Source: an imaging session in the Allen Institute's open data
# Held down by familiar pictures: VIP interneurons in mouse visual cortex

For an hour a mouse watched familiar photographs flash on a screen, and fourteen VIP interneurons in its primary visual cortex stayed nearly silent most of the time. Then the pictures stopped. The mouse did not run or lick, and its pupil stayed close to its usual size. About three seconds later the cells switched on together, and for the next minute the group was more active than in any minute of the task.

VIP cells are best known for following running and arousal. In this animal the screen also had a strong hold on them. One of the eight pictures allowed about ten times more activity than the quietest ones, and nearly all the cells agreed on which. Their well-known response to a skipped picture was almost absent for the first twenty minutes. The simplest reading is that each picture applies a brake to these cells, and that the brake takes seconds to wear off.

## The circuit and the experiment

VIP cells are inhibitory neurons named for the vasoactive intestinal peptide they make. Other work has shown that they chiefly inhibit somatostatin interneurons, which in turn inhibit the dendrites of excitatory pyramidal cells. Active VIP cells can therefore raise the gain of the local cortex. Somatostatin cells inhibit VIP cells in return, so the two form a seesaw. Running tips it towards VIP cells, and high-contrast patterns tip it the other way (Millman et al., 2020, eLife).

The cells here lay 175 micrometres deep, in layer 2/3 of a five-month-old female mouse. They carried the calcium indicator GCaMP6f and were imaged 31 times a second. Activity is given as the percentage rise in fluorescence above rest, averaged over the fourteen cells unless stated otherwise. One very active cell weighs heavily in that average. Near rest a cell may still fire spikes too sparse to see.

In this Allen Institute task, a picture appeared for a quarter of a second, followed by half a second of grey. It repeated for a block lasting typically 20 seconds, and the mouse earned water by licking when it changed. Occasionally a flash was omitted. Five minutes of grey came before and after the task, and a film closed the session. The mouse had seen these pictures in 22 earlier sessions and met omissions in eight.

She was an impatient player who mostly sat or shuffled, moving slower than 2 cm/s for three quarters of the task. She began a bout of licking about every four seconds, and premature licks cut short 716 of 838 trials. Still, she caught 71 of 103 scored changes (69%), against 39% for unchanged pictures at a similar delay from her last lick.

## The cells switch on when the pictures stop

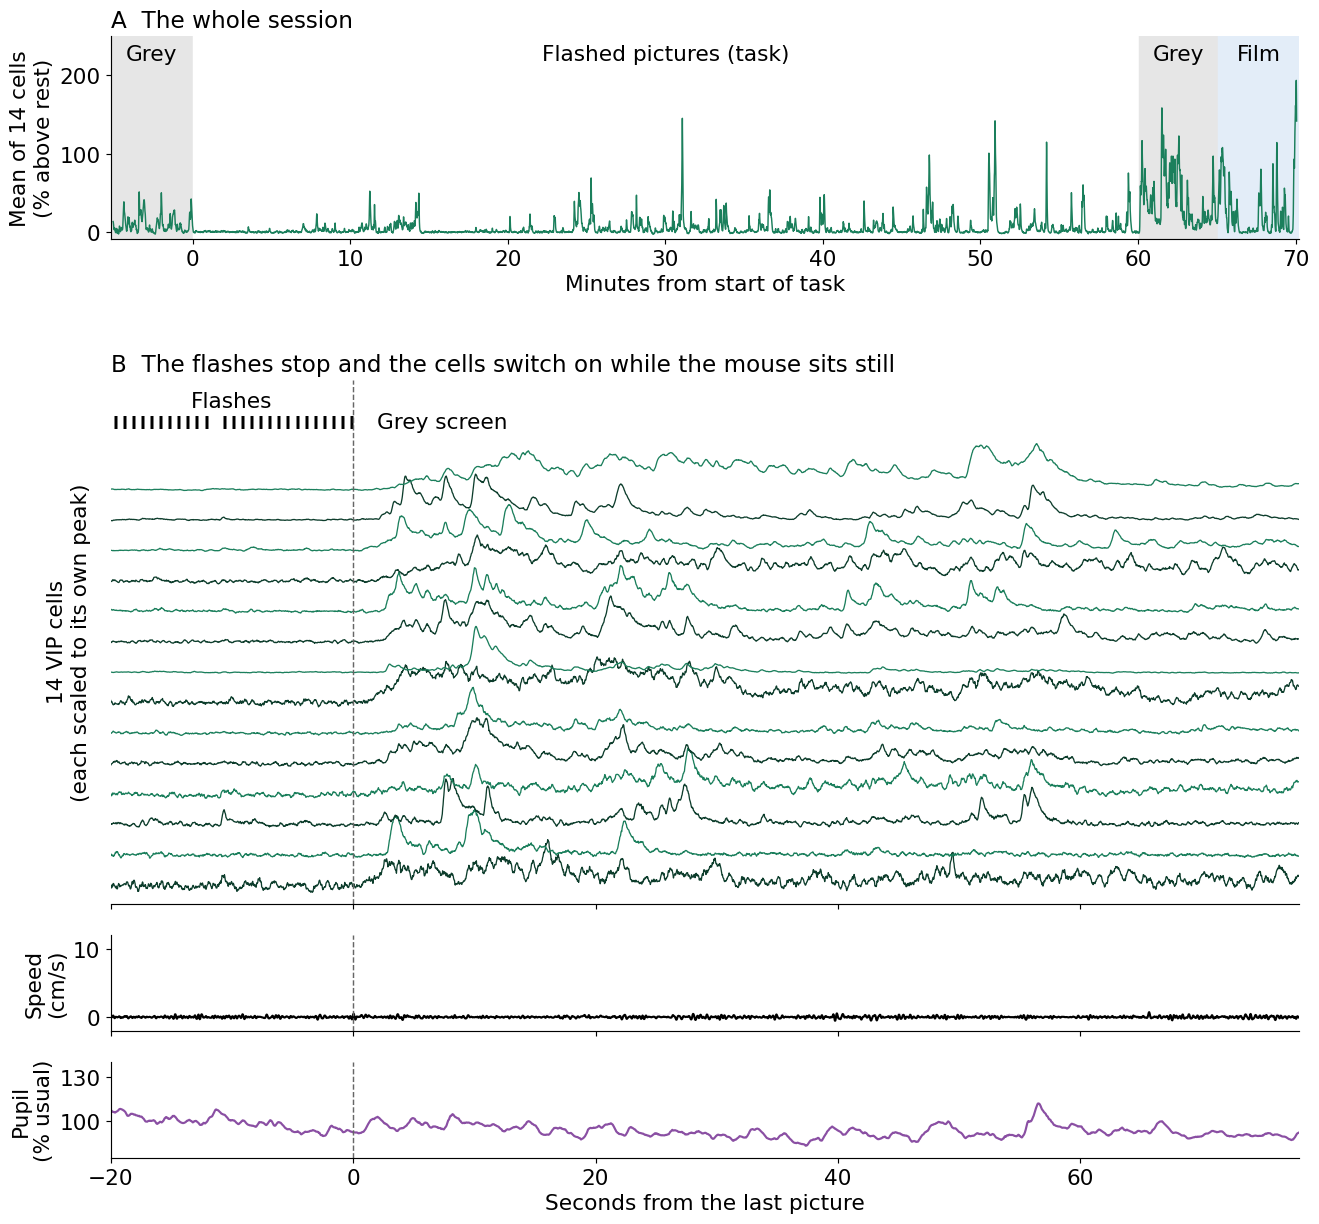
The start of the task quietened all fourteen cells. Activity fell from 10% on the opening grey screen to 0.8% in the first five minutes of flashes. The end of the task raised all fourteen, from 7% in its last five minutes to 40% on the closing grey screen (panel A).

That second transition was a natural experiment, because the mouse happened to sit still through it (panel B). Activity averaged 0.2% in the last 20 seconds of flashes and 46% in the following minute. The busiest minute of the task had reached only 30%, and twelve cells exceeded their own best task minute. Throughout, the wheel moved at less than 0.6 cm/s and there were no licks. The pupil averaged 6% narrower than its usual size in the task. It widened briefly by 9% as the cells switched on, but similar widenings while she sat watching flashes typically brought almost no activity.

The release was slow. The first cell rose clear of its noise 1.4 seconds after the last picture vanished, the median cell at 2.8 seconds, and thirteen within four seconds. The population peaked at about 140% after ten seconds. After a minute it settled to about 15%, with the mouse still motionless.

Pictures that fill only a third of the time can thus keep these cells quiet through the gaps between them. A likely mechanism is inhibition from picture-driven somatostatin cells, or a withdrawal of excitation, that outlasts each flash. The overshoot could be a rebound from an hour of suppression. However, this transition happened only once, and surprise at the end of the task could also have contributed.

## One picture lets nearly the whole group through

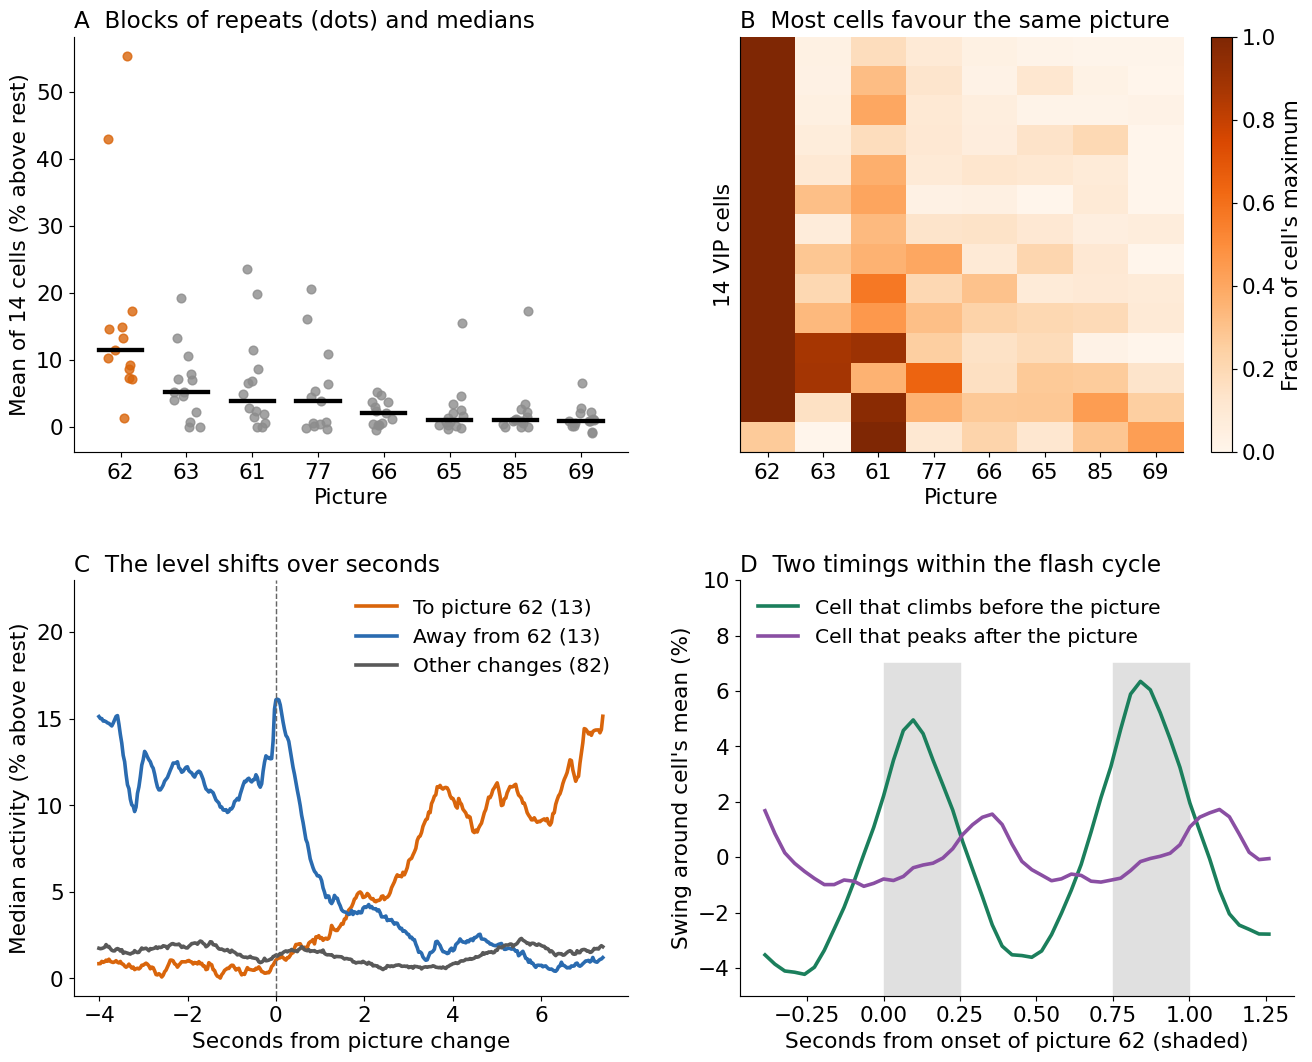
The eight pictures, identified here by catalogue number, were far from equivalent (panel A). A typical block of picture 62 held the population at 11%. Three other pictures gave 4 to 5%, and the remaining four gave 1 to 2%. Twelve of the fourteen cells distinguished the pictures more than shuffled blocks would allow, even after accounting for running, pupil size and time in the session.

The cells did not divide the pictures among themselves. Thirteen were most active with picture 62 (panel B), or nine on a stricter measure that counts only sharp calcium events. Differences among the other seven pictures were weak and leaned on one very active cell. The preferences were fairly stable. A cell's profile across pictures in the earlier half of the blocks matched that in the later half with a median correlation of 0.79, and nine cells kept the same favourite.

Behaviour does not explain this. Speed and pupil size did not differ reliably between pictures. With the mouse stationary, picture 62 still gave 11%, against 1.3% for the rest. On a scale that plays down the rare large bursts, picture identity predicted 20% of the flash-to-flash variation in population activity. Running and pupil size together predicted 23%, and all three about 38%, so the picture and the animal's state were largely separate influences. With the bursts at full size, state predicted twice as much as the picture, 15% against 7%.

So broad an agreement suggests a shared input. Somatostatin cells pool the activity of many pyramidal neighbours, so a picture that drives this patch of cortex weakly would spare all its VIP cells at once. Picture 62 may have little contrast in the part of the scene that this patch views. That is a guess, since the pictures were not available to inspect. It fits the finding that VIP cells prefer faint gratings and are suppressed by strong ones (Millman et al., 2020). It also fits the fact that every cell was less active with picture 62 than with the closing grey screen. Picture 62 did on average exceed the opening grey screen, however, so it may supply some excitation too.

## Activity builds over repeats of that picture, with two timings inside each cycle

Sensory neurons commonly respond most to the first showing of a picture and then adapt. With picture 62 these cells did the reverse (panel C). After a change to it, median activity over the first six flashes ran 1.4, 2.2, 4.7, 5.3, 9.1 and 10%, taking about four seconds to level off. Activity rose after 12 of the 13 such changes, including all six that earned no water, with no consistent change in speed or pupil. When another picture took over, activity fell in 12 of 13 cases, and the median had more than halved by the second flash. Changes among the other pictures left the median low.

The raised level did not consistently fade. Of five blocks of picture 62 lasting 30 to 100 seconds, three ended higher than they began. Across long blocks of all pictures, activity slipped from 2.3% to 1.2% between about 7 and 20 seconds, but running slowed too, so this need not be adaptation. The slow build resembles the release at the end of the task, and both may reflect the previous picture's suppression wearing off. Calcium accumulating in the cells probably adds to the slowness.

A small ripple rode on these levels. Nine cells followed the flash rhythm, with average swings of 0.4 to 3%. Six climbed during the grey gap and peaked within 0.1 seconds of picture onset, as if the picture cut them off. Three peaked at about 0.35 seconds, just after the picture had gone. Panel D shows one of each during picture 62, when their swings were several times larger than average. Eight of the nine kept their timing to about 0.1 seconds between the two halves of the hour.

The first pattern is the known behaviour of VIP cells with familiar pictures (Garrett et al., 2020, eLife). The second suggests that some also receive a late excitation from the picture or its disappearance. It is less secure, becoming marginal when flashes near licks are set aside.

## The response to a missing picture took twenty minutes to appear

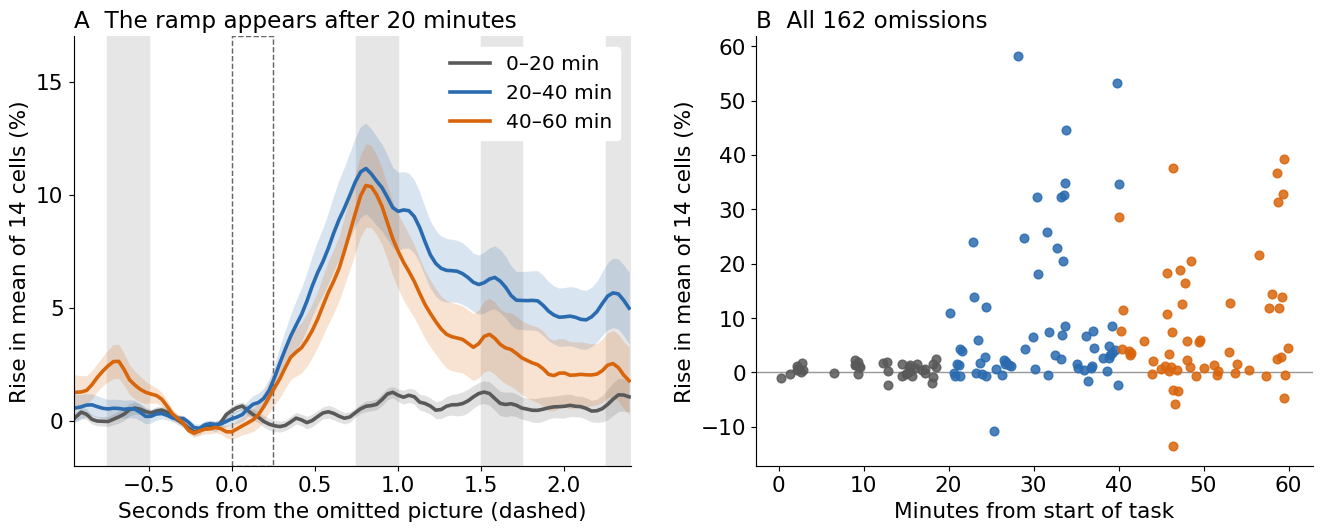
An omission stretches the grey gap from 0.5 to 1.25 seconds, and VIP cells are known to ramp up through it (Garrett et al., 2020). All fourteen did so here, by 6.6% on average over 162 omissions. The ramp reached half height about 0.5 seconds after the picture was due and peaked at 0.8 seconds, just after the next picture arrived. Individual cells reached half height between 0.3 and 0.7 seconds, but their order repeated only weakly across trials. Their ranking by response size was steadier, with a correlation of 0.80 between the middle and last thirds of the task.

The average hides a large change over the hour. In the first twenty minutes the rise was about 0.5%, and none of 39 omissions produced more than 5%. Afterwards it averaged 8.5%, and 50 of 123 omissions passed that mark, compared with 7% of ordinary flashes. Every cell's response grew. It remained erratic, with a fifth of all omissions supplying about 80% of the total. Licking accounted for some of the scatter: the later ramps averaged 4% within a second of a lick and 12% after a pause of more than two seconds.

The obvious explanations cover only part of the growth. With the mouse stationary, the response grew from 0.5% to 7.9%. The pupil was 11% wider later on, but at similar pupil sizes the response still grew from 0.5% to 5.8%. Most early omissions happened to fall within two strongly suppressing pictures, yet for those same pictures it grew from 0.6% to 6.5%. Among the few omissions alike in picture, pupil, movement and recent licking all at once, it grew to about 5%. Resting brightness drifted, probably with the focus, but the response grew both in cells that dimmed and in cells that brightened. Nor had the mouse given up when the ramp appeared: she made 316 lick bouts in the first twenty minutes and 294 in the next, slowing to 188 only in the last.

A dependable alarm for a broken expectation should have worked from the start in so experienced an animal. These cells look more as though they were recovering from suppression, and only sometimes reached threshold before the next picture. Electrical recordings in this task point the same way: firing in visual cortex ramps straight through an omission, with no break at the expected time (Nitzan and Buzsáki, 2025, Science Advances). On this view an omission reveals only the first second of the much larger release seen at the end of the task.

Why the cells became easier to release is unknown. Their overall activity also rose, from 2.6% to 5.9% to 7.4% across the thirds of the task. Inhibition may tire over thousands of flashes, or neuromodulation may shift as thirst eases.

## The cells break out together

For 74% of the task the population stayed below 5%. Against this quiet background came 48 bursts above 30%, typically lasting under two seconds and involving ten of the fourteen cells. They occupied 3.6% of the time but held 36% of the summed signal. Only four came in the first twenty minutes. Most had a recognisable occasion: 25 began while the mouse was moving, 15 just after an omission and 13 during picture 62. These overlapping conditions covered 37% of the task but 40 of the 48 bursts.

Pairs of cells had a median correlation of 0.46, against less than 0.01 when their records were shifted in time. Outside the bursts it was 0.23. Allowing for running, pupil, licking, brain movement and picture identity lowered the overall figure only to 0.41. Glow from the surrounding tissue did not explain it, and neighbours were not clearly more alike than distant pairs. The cells were unequal partners, though: one supplied 48% of the summed signal during the task.

The seesaw offers a possible mechanism. Once a few VIP cells escape, they could inhibit the somatostatin cells that restrain the others, so that the escape spreads. Some VIP cells also release acetylcholine onto one another (Granger et al., 2020, eLife). A common input from outside the area would look much the same in this recording.

## What running achieves depends on the screen

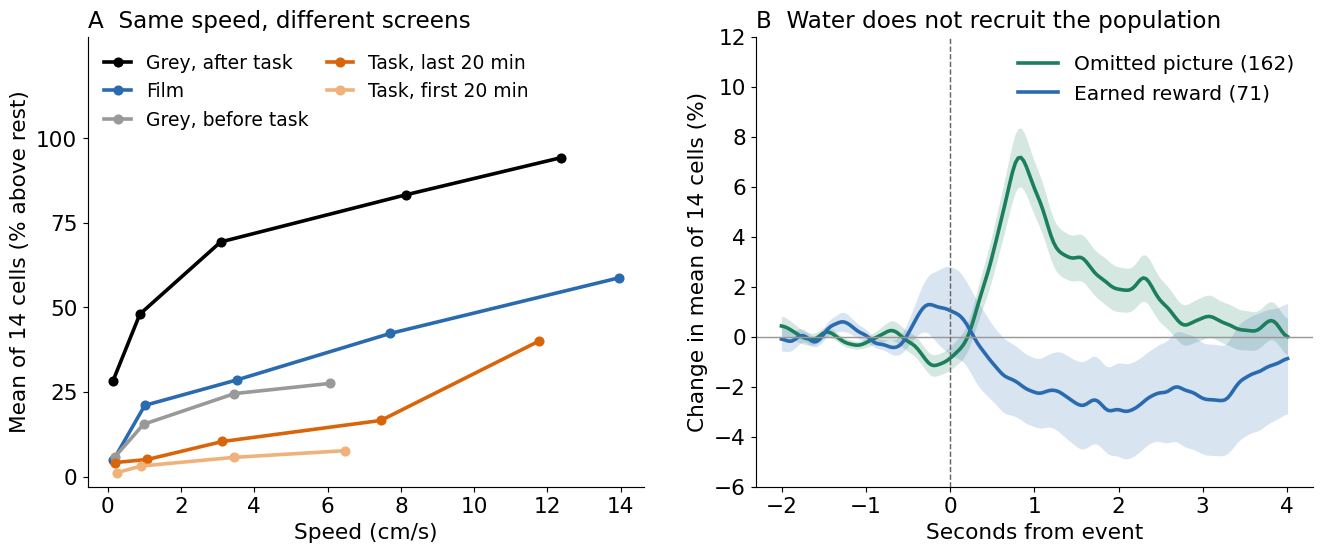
As expected, all fourteen cells were more active when the mouse moved and when her pupil widened. During the task the links were modest, with median correlations of 0.21 for speed and 0.24 for pupil size.

The same speed, averaged over a few seconds, went with very different activity in different settings (panel A). Walking at 5 to 10 cm/s gave 28% on the opening grey screen but only 8% in the first twenty minutes of the task, at a similar pupil size. It gave 17% in the last twenty minutes, 83% on the closing grey screen and 42% during the film, though in those last two the pupil was also much wider. The values for grey rest on only 21 and 14 seconds of walking, and bouts outside the task tended to be longer, so the ratios are rough.

The film helps separate seeing from performing. It demanded nothing of the mouse, yet with her sitting still the cells averaged 5%, against 28% on the preceding grey screen. Visual input without any task may therefore be enough to restrain them. The opening grey screen gave only about 6% when she was still, however, so part of that drop could be the overshoot fading. Running is thought to excite VIP cells through acetylcholine, and here that excitation may work against a visual suppression whose strength determines how much gets through.

## Changes and rewards barely register

The events that mattered most to the mouse did little to the population. Over the 108 picture changes, activity in the first three quarters of a second moved by 0.3%, with a standard error of 0.9%. Median activity just before a change was the same whether she went on to catch it or miss it, at 1.3% and 1.5%. Earned water widened her pupil by 5%, but activity in the next two seconds changed by −1.7%, with a standard error of 1.4% (panel B, where shading marks the standard error).

Three cells did brighten slightly at reward and two dimmed, but this was probably movement. The brain shifted with each bout of licking, and unrewarded licks produced almost the same pattern across cells (correlation 0.94). Cells that brightened with licking were also those that drifted brighter over the hour (correlation 0.86), as expected if licking nudged them into or out of focus.

This contrasts with mice learning a sound discrimination, in which reward activated most VIP cells across the cortex, visual cortex included (Szadai et al., 2022, eLife). Here the water may have been too familiar to recruit them, or the continuing flashes may have masked the signal. A response of a few percent could also be hidden by the movement.

## What this suggests about the circuit

The measurements come from fourteen cells in one mouse on one day. They show a group that acts largely as a unit, whose level depends on the current picture, the time since the last one, the animal's movement and the time spent in the task.

The interpretation is that these VIP cells signal how little visual drive their patch of cortex has had over the last few seconds, and that arousal and some slower change across the hour amplify this signal. Through their known connections, they would then raise cortical gain when input is weak or absent and withdraw when it is strong. Neither somatostatin nor pyramidal cells were recorded, so that step is untested here. The account predicts that somatostatin cells at this spot would respond least to picture 62, and that longer omissions would produce ramps that keep growing for several seconds.

